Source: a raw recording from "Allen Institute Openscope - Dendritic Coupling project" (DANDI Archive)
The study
The collection tests predictive-coding ideas by asking whether coupling between apical dendrites and cell bodies of pyramidal neurons depends on how well visual input matches predictions. Mice were habituated to Gabor sequences and natural movies, whose patterns were violated in later sessions.

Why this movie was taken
It is one recording of many, with movies only in their habitual forward direction. Awake head-fixed male mouse 661749 (Cux2-CreERT2;Camk2a-tTA;Ai93, 93 days old), free to run on a wheel; primary visual cortex. Layer 2/3 pyramidal neurons express GCaMP6f (brighter when calcium rises). Two-photon planes recorded simultaneously: left, nominal 60 µm, aimed at apical dendrites (may include upper somata); right, nominal 185 µm, aimed at cell bodies. Bright cells can ghost at the same spot in the other panel. Raw rate 9.5 Hz, 3 frames averaged, so about 0.31 s per frame, 50.12 s in all; denoised and motion-corrected by the authors; fixed contrast set separately per panel; scale not recorded. Movies: 'Touch of Evil' 0.8-9.8 s, 'flower' 10.8-19.8 s, 'Touch of Evil' 20.8-29.8, 30.8-39.8 and 40.8-49.8 s; blank screen for 1 s between. Running (2.5 s means, up to 25 cm/s) mainly at 0-7.5, 15-22.5 and 32.5-42.5 s.

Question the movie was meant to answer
Does fluorescence change in either plane during familiar movies, blanks or running, where and when, and do the planes change together?

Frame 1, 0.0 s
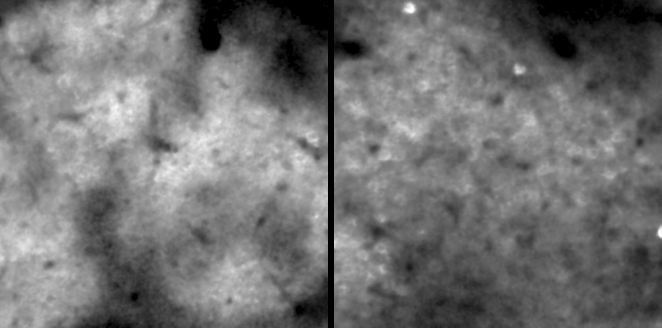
Layer 2/3 pyramidal neurons of primary visual cortex are being sampled at two depths: the shallow plane should cut their apical tufts, the deeper one their cell bodies. In these cells, feedforward visual input arrives largely on basal and proximal dendrites, while feedback and neuromodulatory inputs reach the tuft in layer 1. Spikes and dendritic events open calcium channels, and GCaMP6f brightens within tens to hundreds of milliseconds, then fades more slowly. The recording asks whether familiar movies, blanks or running raise calcium in either compartment, and whether both rise together.

The mouse is running and the first movie is 0.8 s away, so any activity now is not a response to that clip. The shallow plane glows as a nearly continuous felt of fine processes too dense to resolve, interrupted by dark gaps that are probably blood vessels and their shadows. In the deeper plane most somata barely stand out from the neuropil, some as faint rings around dark centres, as expected when GCaMP is excluded from the nucleus and calcium is low. Three compact profiles, one at the field edge, are far brighter. They may be firing, or may simply be indicator-filled cells with persistently high signal; only later frames can separate these.

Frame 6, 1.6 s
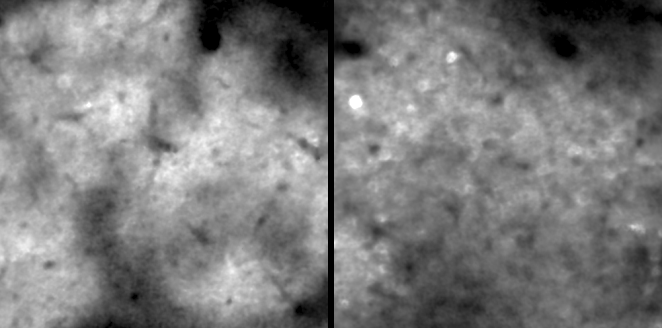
Different layer 2/3 somata take turns being active, a sparse pattern that spans the first movie's onset, and the neuropil of both planes begins to brighten soon after it. The three somata bright at the start fade, two within about 0.6 s and the edge cell by about 1.3 s, so they carried calcium transients rather than permanently high indicator, which settles the earlier question. Two others, toward the right and the lower left, brighten around 0.6 s and dim again, too close to onset to attribute to the clip.

After onset, one upper soma goes from a faint ring to a bright profile and stays bright. Another jumps to display saturation between 1.3 and 1.6 s, probably a spike burst. Visual drive could explain these later cells, but the mouse is also running and active cells preceded the clip.

Between 1.3 and 1.6 s the diffuse signal rises by a few percent in both planes at once, more in the deep one, so many fine processes probably gain calcium together, from visual input or arousal. Within the apical plane, fine processes near its lower centre also brighten slightly from about 0.9 s, perhaps local dendritic calcium. No matching soma brightens directly beneath, but tufts can run obliquely, so this does not show uncoupling.

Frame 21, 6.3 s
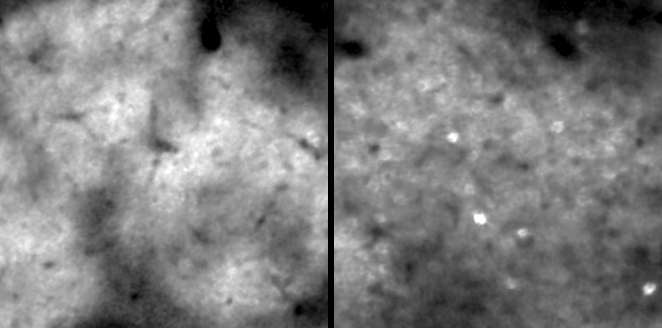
Layer 2/3 somata keep taking turns, then several rise nearly together late in the interval. Both somata bright at 1.6 s are near baseline by 2.5 s. Others follow: a lower-left cell around 2.8-3.2 s, and a small lower group at 3.8 s. After a lull, one cell near the lower right edge is bright by 5.7 s, and at least four scattered somata join it by 6.3 s. Shared drive from this moment of the clip is a plausible cause, but running or chance could also explain it. Repeats of the clip can test this near 26.3, 36.3 and 46.3 s.

The neuropil stays above its pre-clip level in both planes, by roughly 3-5% in the shallow plane and 3-8% in the deep one, with peaks near 1.9 and 4.1 s and a small rise with the late cluster. Large numbers of processes therefore probably share calcium during this running, viewing period, although brain motion or blood flow could contribute.

In the shallow plane, one round, soma-sized profile saturates by 2.5 s and fades over about 3 s. No deep cell lights up at that spot, so it is probably a superficial cell body with a burst of spikes, not a ghost. The lower-central fine processes build to a peak around 4.4 s, then fade, as expected of a sustained local calcium event.

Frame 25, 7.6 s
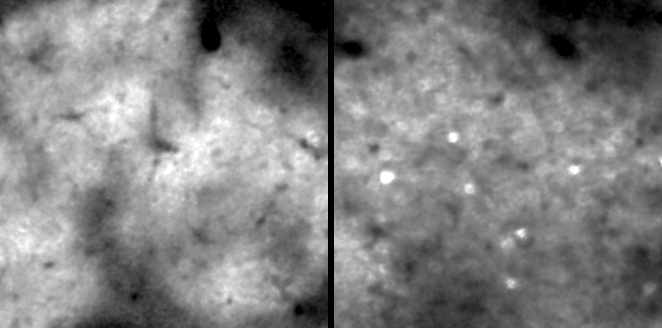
Somatic activity passes to a new set of layer 2/3 cells in about a second, so the late group was a brief episode rather than a sustained rise. The cell saturated at 6.3 s is nearly back to baseline by 6.9 s, consistent with firing stopping and GCaMP6f decaying. An upper-right soma peaks at 6.6 s and is gone by 7.3 s. A left-hand cell then saturates at 7.3 s, and others brighten by 7.6 s. Some cells fire again: the upper central soma dims and recovers, and two adjacent lower cells peak in alternation, so even close neighbours are not driven in unison.

Successive moments of the clip activating differently tuned cells would explain this turnover, but so could internally generated activity while running slows. Repeats near 27.5, 37.5 and 47.5 s can test it.

The apical field holds its raised level until 7.3 s, then brightens broadly at 7.6 s, together with the deep neuropil. Diffuse calcium across many processes thus rises just after the somatic bursts begin, which a shared input to both depths would explain. Before this, faint puncta at the left of the apical plane light at about 6.9 s, possibly local dendritic calcium; they precede the left soma's burst and are not directly above it, so a link is unproven.

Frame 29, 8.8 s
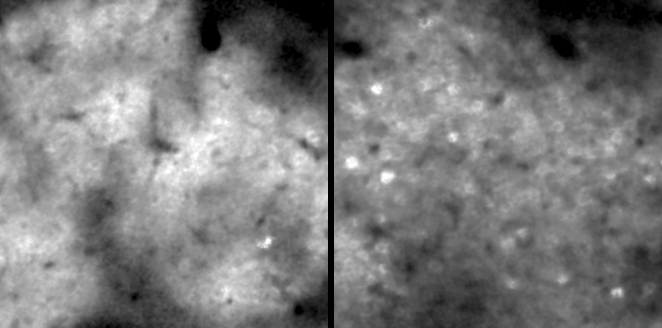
The bright layer 2/3 somata dim just as the neuropil of both planes reaches a brief common peak, and then a partly new set fires. At 7.9 s the apical field is about 9% and the deep neuropil about 11% above their quiet levels, and many small apical spots flash across the field; both planes are falling again by 8.5 s. The sudden local spots favour calcium in many dendrites over a brightness or focus change, and the matched timing suggests an input reaching both depths. The somata bright at 7.6 s are already decaying but have not reached baseline, so population neuropil and individual spiking cells do not follow one another closely.

By 8.5 s the left-hand cell saturates again, a second burst, while a lower cell peaks and an upper-left soma switches on. By 8.8 s the lower cell has faded and the left-hand one is dimmer, and a soma at the left edge and another at the lower right have joined.

The peak falls near the recorded end of running, so a moment of the clip, an arousal change or both could cause it; repeats near 27.9, 37.9 and 47.9 s can test this. Somatic firing resumes with the clip still playing, so running is probably not required for it.

In the apical plane, one compact profile outlasts the surge, lighting at 8.2 s and nearly gone by 8.5 s, and another appears at 8.8 s. Neither has a matching bright deep cell, so ghosts are unlikely; they are probably local dendritic calcium or superficial somata.

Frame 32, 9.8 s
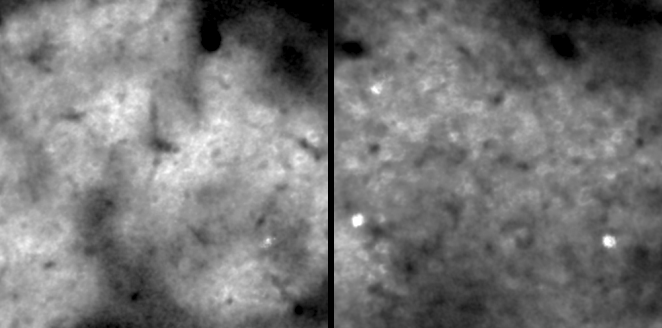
Layer 2/3 firing narrows to fewer cells as the clip ends, with some bursts stopping as others start. The left-hand soma dims by 9.1 s, while the left-edge cell stays bright then and is near baseline by 9.5 s. The upper-left soma sustains its calcium until 9.5 s before fading. A lower-left soma jumps to saturation at 9.1 s, and a right-hand one by 9.5 s; both stay saturated at 9.8 s. Both began before the blank, so neither is an offset response. They occur outside the main recorded running period, consistent with clip drive or internal activity. Repeats near 29.1-29.5, 39.1-39.5 and 49.1-49.5 s can test this.

In the shallow plane, the compact lower-right profile peaks around 9.1-9.5 s and is mostly gone by 9.8 s. It lies almost over the right-hand soma but leads it, which argues against a simple ghost. It could be that cell's dendrite, or a separate superficial cell or process. The neuropil of both planes meanwhile sinks toward its quiet level, even as these somata saturate, so the diffuse signal is not simply their spread-out light.

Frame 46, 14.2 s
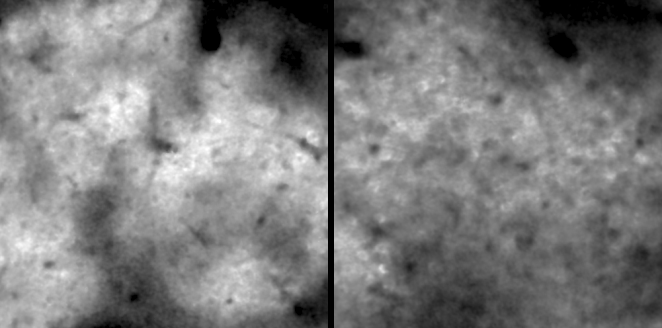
Layer 2/3 somata fall nearly silent across the blank and stay mostly quiet as the flower clip plays. By 10.4 s, early in the blank, the right-hand soma is back to baseline and the lower-left one is nearly there, consistent with spiking stopping and GCaMP6f decaying. One upper-left soma, a close neighbour of the cell active at 9.8 s, is dark at 10.7 s and near its peak by 11.0 s, then dims by 12.0 s and is gone by 12.6 s. It fires within about half a second of clip onset, so an onset response is plausible, but one burst cannot establish it. No strong somatic burst is evident from 12.6 to 14.2 s.

The lull falls outside the main running periods, but several cells fired at 8.5-9.8 s outside them too, so stillness alone does not explain it. This clip may drive fewer of these cells, or arousal may have dropped; running resumes near 15 s and can test the latter.

The neuropil also falls back in both planes by 10.1 s, as the blank begins, and stays low, with little change during the upper-left burst. From 13.9 to 14.2 s it rises by a few percent in both planes while the somata are still quiet. Many processes can therefore gain calcium before any bright cell fires, perhaps through subthreshold or long-range input. The compact apical profile is gone by 10.4 s.

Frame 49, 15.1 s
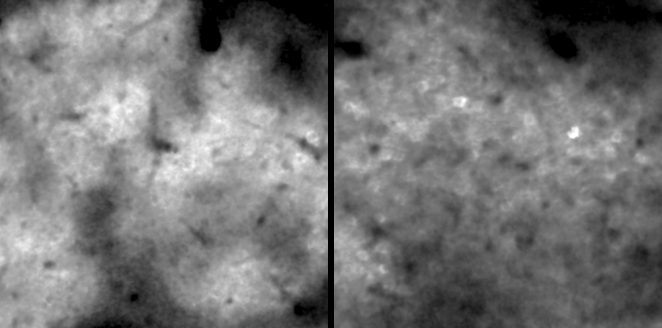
Layer 2/3 firing returns while the flower clip is still playing, again in scattered cells rather than across the population. By 14.5 s a right-edge soma and an upper-left one brighten, along with a weaker central cell. The right-edge cell is already dimming at 14.8 s, when a right-hand soma jumps from baseline to saturation, probably a spike burst, and an upper central soma joins it. By 15.1 s those last two remain bright while the earlier three have faded, so the lull ends in staggered bursts.

The neuropil of both planes peaks around 14.2-14.5 s, about as the first somata light, and is already falling at 15.1 s while the later two stay bright. A shared depolarizing input that brings a few cells to threshold would explain this order. Running resumes at about this time, and in other work mouse V1 depolarizes at the onset of running (PMC5883328), so arousal is a plausible source. The 2.5 s running averages cannot order the two, however, and a moment of the clip could do the same. The flower clip plays only once here, so no repeat can separate them.

No apical profile lights directly above the saturated right-hand soma, though its tuft may lie elsewhere.

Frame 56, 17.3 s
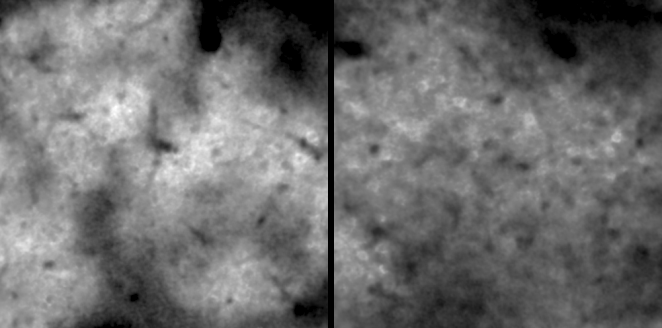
Layer 2/3 firing passes through two overlapping somatic bursts and then nearly stops, although the mouse is recorded as running throughout. The right-hand soma that was saturated at 15.1 s is near baseline by 15.4 s, which fits a brief burst followed by GCaMP6f decay. The upper central soma instead builds from moderate brightness at 15.4 s to saturation by 16.4 s, so it probably kept adding spikes. A neighbour to its right is bright by then and saturates at 16.7 s as the first dims. Both are near baseline by 17.3 s, and a few scattered cells give weaker, shorter transients.

Running therefore does not hold these cells active, which weakens arousal as a sufficient cause of the 15.1 s return. It may still raise excitability, with moments of the clip or internal activity selecting which cells fire.

Both planes' neuropil rises again around 16.1-16.4 s and then falls below its earlier level by 17.3 s, so the diffuse signal follows the same rise and stop. In the apical plane, a small profile almost above the upper central soma brightens from 15.8 to 16.4 s, peaking at 16.1 s, and is gone while that soma is still bright at 16.7 s. It could be the cell's own dendrite joining only part of the burst, and other saturated somata leave no comparable ghost. A second apical profile to its left lights at the same time without a bright soma beneath, so shared local dendritic input is an alternative. No profile matches the neighbour's burst.

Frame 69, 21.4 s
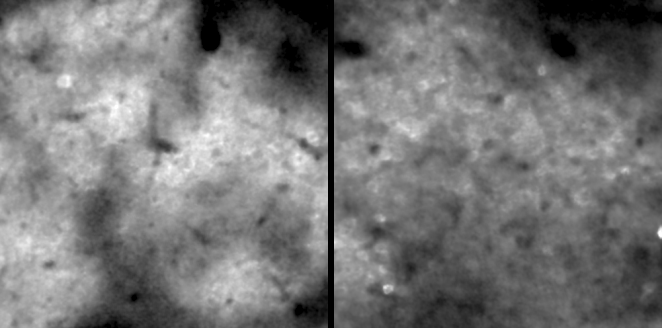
Layer 2/3 somata stay nearly silent through the rest of the flower clip despite running, then become active around the blank. The neuropil of both planes reaches its lowest level of the recording so far at 17.7-18.3 s. In other work, mouse V1 depolarizes at run onset and then hyperpolarizes as running continues (PMC5883328), which would fit this trough after the earlier rises, though fluorescence does not report voltage. Only weak, brief somatic transients appear from 18.0 to 19.5 s. By 20.2 s, a left-central soma and a right-edge one are saturated and a third is bright. By 20.8 s, the left-central cell is fading while scattered others brighten, and only the edge cell stays saturated at 21.4 s, when a lower-left soma joins. The edge cell lies where one was bright at 0.0 s.

Neurons fell quiet in the first blank, so the blank alone does not set the outcome. Responses to the flower clip ending, running or internal activity could each explain this activity. The lower-left cell may be responding to the new clip.

In the shallow plane, a soma-sized profile is already bright at 19.5 s, before the blank, and fades only partly after 20.2 s. It lies at the position of the cell that saturated at 2.5 s and again has no deep match, so one superficial soma has probably fired during both 'Touch of Evil' and the flower clip, each time while the mouse was running. A tiny profile near the deep edge cell also brightens around 20.2 s, possibly its dendrite.

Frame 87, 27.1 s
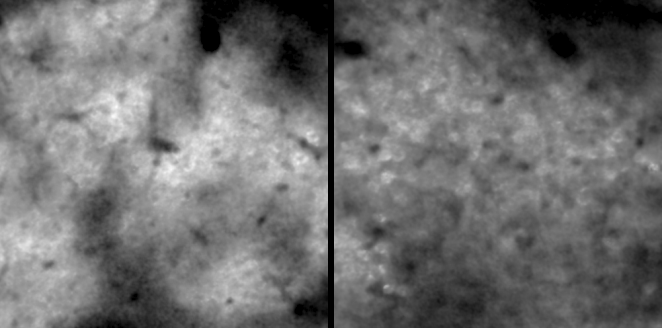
Layer 2/3 somata again fire in scattered turns during the second 'Touch of Evil', and continue after the recorded running ends near 22.5 s, so running is probably not required. An upper soma is saturated at 22.4 s, weaker left-hand and upper cells follow at 23.3 s, and a lower-left soma saturates at 24.3 s. A left-edge cell is bright for much of 23.0-25.8 s, amid relative quiet at 25.2 s. Three somata are bright at 26.2 s and have faded by 27.1 s: the lower-left cell seen at 21.4 s, and a central and a lower-central one at the positions of two cells in the 6.3 s cluster. This cluster at the same clip moment therefore brings back some of the same cells, now without running, which supports clip drive.

The superficial soma active at 2.5 and 19.5 s, still partly bright, saturates again by 22.1-22.4 s and fades over about 3 s. This second burst comes at the same clip moment as the 2.5 s event, but the first came during the flower clip, so tuning to this moment cannot be its only drive; running or arousal may help.

At 24.3 s a small apical profile lights with the lower-left soma and peaks at 24.6 s, and both have dimmed by 25.2 s. Their lateral offset argues against ghosting and permits a slanting dendrite, but coupling is unproven. The neuropil varies by only about 2% in either plane, much less than in the first showing, when the mouse ran.

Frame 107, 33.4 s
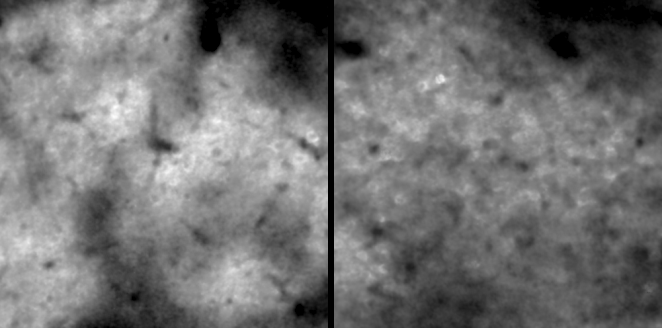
Layer 2/3 somata repeat much of their earlier pattern as 'Touch of Evil' nears its end, which strengthens the case for clip drive. The left-hand cell saturates at 27.4 s and a lower one follows at 27.7 s, at the positions and clip moments of the 7.3-7.6 s bursts. Somatic firing is sparse at 28.1 s, and an adjacent lower cell fires at 28.4 s. By 29.3 s two upper somata are bright and a lower-right one is saturated, with a small apical profile almost directly above it. The 9.1-9.5 s pairing therefore appears to recur at the same clip moment, this time without main-period running. The strong lower-left burst of 9.1 s is not evident, so the repeat is partial.

By 30.3 s, in the blank, the apical profile has gone while the soma is only dimming. Their different time courses argue against simple ghosting and fit a dendrite of that cell, or a separate cell tuned to the same moment.

The broad two-plane surge of 7.9 s does not recur at 27.7-28.1 s. The neuropil stays flat in both planes while the mouse is largely still, so that surge needs more than the clip, perhaps running or arousal.

A left-central soma begins to fire at 30.6 s, just before the third showing, and peaks at 30.9 s; two upper neighbours are bright at 33.4 s, as running resumes. The superficial cell active at 2.5 and 22.4 s shows no matching event by 32.5-33.4 s, so any clip tuning is unreliable.

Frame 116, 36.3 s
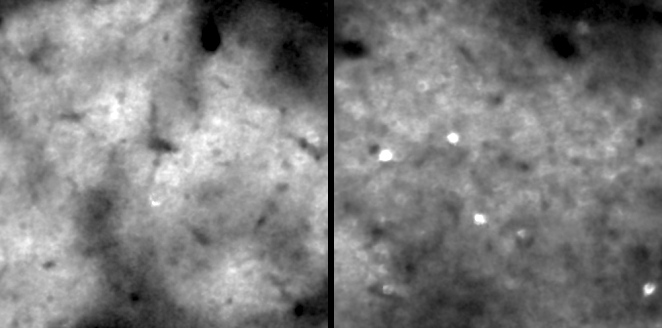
Layer 2/3 somata fall quiet, then several fire in quick succession, at about the moment of the clip that brought clusters near 6.3 and 26.2 s. After the two upper neighbours fade, a lower-right edge cell gives a modest transient at 34.0-34.4 s and nearly returns to baseline. A left-hand soma saturates by 35.3 s, an upper-central one and the edge cell again by 35.9 s, and a lower-central one by 36.3 s. The upper-central and lower-central cells lie where cells fired in both earlier clusters, and the edge cell echoes 5.7 s, so the same cells probably recur, which strengthens the case for clip drive. The 26.2 s cluster came without main-period running, so running is probably not the cause. The left-hand soma did not join those clusters, so the match is partial.

As running resumes, the neuropil of both planes rises briefly around 34.0 s and again with the cluster at 36.3 s. It was flat while the mouse was still, which fits a running- or arousal-related gain on many processes.

In the shallow plane, lower-central processes brighten at 34.0-35.0 s and fade, at about the clip moment of their first-showing peak. The superficial soma active at 2.5, 19.5 and 22.4 s saturates again at 34.7 s without a deep match, about 2.5 s later in the clip than before, so this burst follows running better than clip time. At 36.3 s a small crescent brightens beside the position above the lower-central soma, possibly its dendrite.

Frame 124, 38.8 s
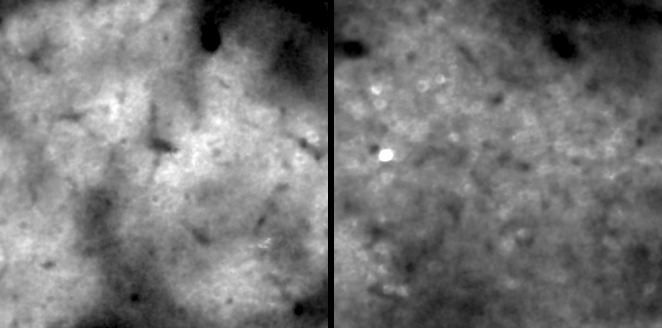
The neuropil of both planes surges together at 37.8 s, the same moment of 'Touch of Evil' as the 7.9 s surge, while layer 2/3 somata hand activity from cell to cell. The apical field climbs to about 7% and the deep neuropil to about 8% above quiet, with small apical spots flashing at several sites, and both are back near 3% by 38.5 s. This moment of the clip brought no surge at 27.9 s, when the mouse was still, so clip input combined with running or arousal is the likeliest cause.

The left-hand soma fades by 37.2 s, the soma just below it, which also fired at 7.3 and 27.4 s, saturates at 37.5 s, and by 37.8 s they have swapped, so near neighbours again fire separately. Two adjacent lower cells also peak in turn, at 36.6 s and 37.2-37.5 s, at the positions of the pair that did so in the first showing, which supports clip tuning. The upper of the two left-hand somata stays saturated through 38.8 s, probably through repeated spiking. Most others fall quiet despite recorded running, so running alone does not sustain them.

In the shallow plane, the small crescent fades by 36.6 s while the lower-central soma stays bright, so their calcium does not fall together. The small lower-right profile that paired with a soma at 9.1 and 29.3 s lights at 38.1-38.5 s and dims at 38.8 s without that soma beneath, probably local dendritic calcium or a superficial cell.

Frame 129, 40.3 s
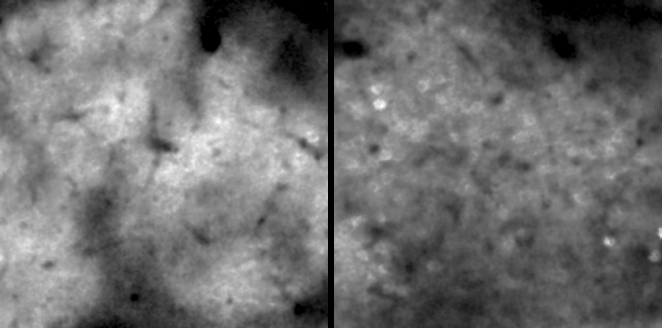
Layer 2/3 somata fire in a staggered cluster at the end of the third clip. As the persistent left-hand cell decays, central and lower-central somata peak at 39.1-39.4 s, then an upper-left one at 39.4 s. Its neighbour just below saturates only at 40.0 s, but was rising before the blank.

The lower-right soma and the small apical profile almost above it brighten again by 39.4 s, saturate together at 39.7 s, and the profile is gone by 40.3 s while the soma is still dimming. This third pairing at the same clip moment, with and without main-period running, strongly supports clip drive. The profile's weaker flash at 38.5 s, without its soma, and the slight offset argue against ghosting. A dendrite of that cell fits, but a similarly tuned neighbour remains possible.

By 40.3 s two right-edge somata brighten, possibly responding to clip offset, though running continues. The neuropil of both planes has by then fallen to its quiet level, within half a second of the blank, much as it did after the first showing. Loss of visual drive could explain this fall, since the mouse is still running.

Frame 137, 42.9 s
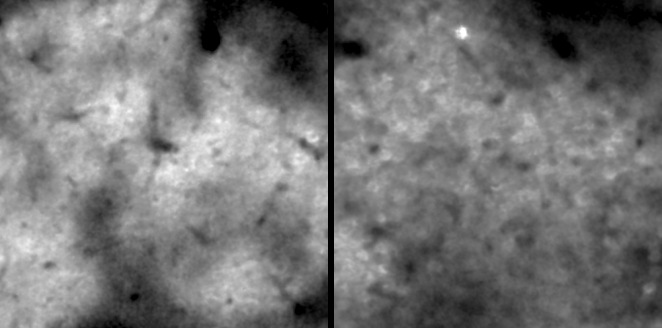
Layer 2/3 somata pass brief bursts to one another as 'Touch of Evil' restarts, with no population-wide response to its onset. The upper-left pair and the lower-right soma have largely faded by 40.7 s, still in the blank. The upper right-edge cell is nearly gone by 41.3 s, while the lower one stays bright into the new clip and is faint by 42.6 s. The upper one appears to be the cell that was bright around the 20.2 s blank. Both episodes came during running, so running might favour an offset response.

After onset, an upper-central soma is bright at 41.3-41.6 s, at the position of the cell that fired 0.5 s into the first showing. An upper-left soma saturates at 41.9 s, then has faded by 42.6 s; it lies where a cell burst at the onset of the flower clip, so it may respond to clip starts or to features in both. A top soma has yet to burst at 42.6 s and saturates at 42.9 s. These brief transients fit short spike bursts, some of them clip-selected.

The superficial cell active at 2.5 and 22.4 s again shows no event near 42.6 s, further weakening its clip tuning. The neuropil of both planes stays within a few percent of its quiet level, without the clear rise seen early in the first showing, and no profile matches the three newly active somata.

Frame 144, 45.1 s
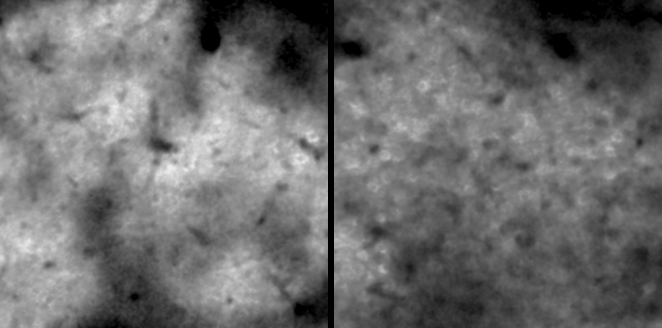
Layer 2/3 somata pass short bursts among lower-lying cells, then fall nearly quiet midway through the fourth 'Touch of Evil'. The top soma is still bright at 43.2 s but near baseline by 43.5 s. A lower-right edge cell peaks at 43.2 s, and the right-edge cell seen around the 20.2 and 40.3 s blanks fires strongly at 43.5-43.8 s, in mid-clip, so it is not a pure offset cell. A lower-central soma brightens at 43.5-43.8 s, and a lower-left soma and another near the bottom are bright at 44.1 s. Two more, lower-left and lower-central, peak together at 44.4 s, dim in parallel and are gone by 45.1 s, as expected of brief bursts followed by GCaMP6f decay.

This sequence follows the recorded end of running, so running is probably not required. The lower-central soma of 43.8 s and the one near the bottom lie where cells fired at the same clip moments in the first two showings, near 3.8-4.1 and 24.0 s, which supports clip drive, although other members of the group differ.

The deep neuropil rises by a few percent with these bursts and the apical field barely changes. The lower-central apical processes show no clear rise at the moment they were bright in the first and third showings, both with running, so clip content alone does not drive them. The paired somata also lack a visible apical match, though their tufts may lie elsewhere.

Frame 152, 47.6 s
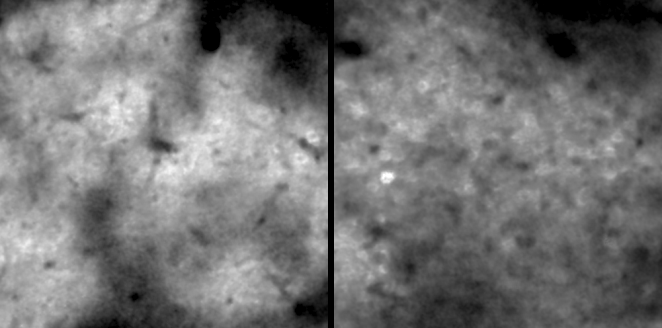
Layer 2/3 somata break their silence in sequence, at clip moments where similarly placed cells fired before. After quiet at 45.1-45.4 s, a lower-right edge cell is bright at 46.0 s, echoing 5.7 and 35.9 s. A lower-central soma is rising then and saturates at 46.3 s, as one did at 6.3, 26.5 and 36.3 s, and is gone by 47.3 s. A left-hand soma then goes from a faint ring to saturation by 47.6 s, echoing the 7.3, 27.4 and 37.5 s bursts there.

Two cells judged the same by position have thus fired at matching moments in all four showings, which strongly supports clip drive and, outside the main running periods, shows that running is not required. The cluster is smaller than before: the upper-central cell that joined it in the first three showings stays silent. Responses therefore vary between showings, as expected if internal state sets how strongly each cell fires.

The apical plane stays steady. The crescent seen beside the lower-central soma's position at 36.3 s is not evident now, which weakens its reading as that cell's dendrite.

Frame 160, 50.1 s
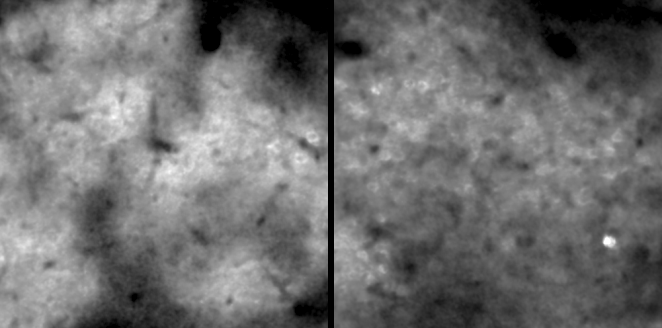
Layer 2/3 somata pause, then a few fire as the fourth 'Touch of Evil' ends, again matching earlier showings. The left-hand cell has nearly faded by 47.9 s, a short burst like those at 27.4 and 37.5 s; its upper neighbour, which stayed active late in the third showing, is silent. A lower-central soma flickers up at 48.5 s, where one fired at 28.4 s, then an upper-left one brightens by 49.2 s, peaks at 49.5 s and fades after 49.8 s.

A lower-right soma, apparently the one active near this clip moment before, rises faintly from 48.9 s and is saturated by 49.5 s. Its rise precedes the blank, so this supports clip drive rather than an offset response, outside main-period running.

No apical profile lights above it this time. That argues further against ghosting, and shows the pairing is not obligatory: dendritic calcium may have stayed low, or the profile belongs to another cell.

The neuropil of both planes stays flat at 47.9 s. The broad surge at this clip moment has thus come in the two showings with main-period running before or during it, at 7.9 and 37.8 s, and in neither of the two without, so running or arousal probably gates it, while single somata keep their timing in either state.

